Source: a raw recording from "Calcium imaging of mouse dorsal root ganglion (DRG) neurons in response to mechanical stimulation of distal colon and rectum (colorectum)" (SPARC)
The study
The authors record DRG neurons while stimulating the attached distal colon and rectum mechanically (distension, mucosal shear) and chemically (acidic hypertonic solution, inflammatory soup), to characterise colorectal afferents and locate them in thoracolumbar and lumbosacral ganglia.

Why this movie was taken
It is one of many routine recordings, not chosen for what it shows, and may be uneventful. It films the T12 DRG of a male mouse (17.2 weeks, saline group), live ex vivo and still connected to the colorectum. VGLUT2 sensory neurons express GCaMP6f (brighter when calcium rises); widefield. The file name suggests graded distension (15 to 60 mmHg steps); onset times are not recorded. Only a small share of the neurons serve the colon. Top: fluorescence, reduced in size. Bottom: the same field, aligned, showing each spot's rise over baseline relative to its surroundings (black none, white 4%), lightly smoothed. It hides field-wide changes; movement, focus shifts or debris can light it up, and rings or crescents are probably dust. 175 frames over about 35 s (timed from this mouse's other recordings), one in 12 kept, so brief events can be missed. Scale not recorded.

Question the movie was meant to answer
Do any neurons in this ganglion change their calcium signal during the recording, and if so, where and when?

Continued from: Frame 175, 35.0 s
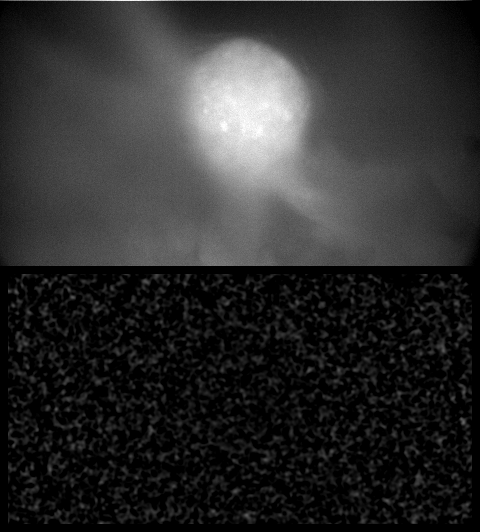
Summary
The T12 ganglion houses sensory somata whose axons link peripheral tissue to the spinal cord. Spikes invading a soma open calcium channels; GCaMP6f brightens, then dims as pumps and mitochondria remove calcium. Until about 12.7 s no neuron responded clearly, though one spot near the centre stayed about 1% bright from the start and faded by about 14 s, possibly a deep cell settling from earlier activity. The first neuron, near the margin, began loading calcium at 12.9 s, peaked near 14 s and declined slowly until about 21 s. The second, about two soma widths away, began near 16.7 s, passed the map's 4% ceiling, dipped and recovered between 20 and 22.5 s, peaked near 24 to 26 s at about 10% in the unclipped fluorescence, and cleared briskly after 29 s. A third neuron gave two brief pulses (20.7 and 21.9 s), a fourth across the ganglion was active from about 20.9 s with a second rise at 29.4 s, and a fifth gave one pulse near 28.8 s. By 35.0 s the first was at rest; the second and fourth kept a trace.

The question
Yes, a few neurons changed their calcium signal. Two are strong, both near one margin of the ganglion: the first from 12.9 to about 21 s, and the second from 16.7 to about 32.6 s. At 17.5 s both are lit in separate places; at 23.9 s the second is at the map's ceiling and the fourth, across the ganglion, is faint. Three weaker cells also responded: the third (20.3 to 22.5 s), the fourth (20.9 to about 34.4 s) and the fifth (28.0 to about 31 s). The frames at 0.0 and 10.1 s show no clear response. The movie answers where and when for these cells, but not for deep cells or field-wide changes. It cannot show whether distension caused the activity, because pressure times are missing.

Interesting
1. The first and second neurons differ in time course: a peak with slow decline over about 7 s against about 11 s near maximum. They could be faster- and slower-adapting afferents; splanchnic muscular afferents adapt faster than pelvic ones (PMC6288476). I am confident of the difference, but not of the cause. Repeated pressure steps with single-fibre recording would test it.

2. In a recording of the same ganglion and focal plane labelled mucosal shear, the third, fourth and fifth neurons are active again, the third with the same double pulse, while the first and second stay silent. The first and second are therefore the better candidates for distension-driven cells. The other three either respond to both stimuli or fire spontaneously; in mice, colorectal afferents answering both stretch and mucosal distortion are reported only in the pelvic supply (PMC6288476), so spontaneous firing or another organ is plausible. One recording of each cannot settle it; repeats and unstimulated recordings would.

3. The two strong responders are near neighbours, with onsets about 4 s apart. This could reflect clustered afferents of different threshold, signalling through satellite glia, or chance; two cells cannot decide. Clustering of high-threshold colorectal afferents is known in L6 (PMC6513768), and glial coupling rises in colitis (PMC4602093), but this mouse is from the saline group. Retrograde tracing would test clustering, and gap-junction block would test coupling if the sequence repeats.

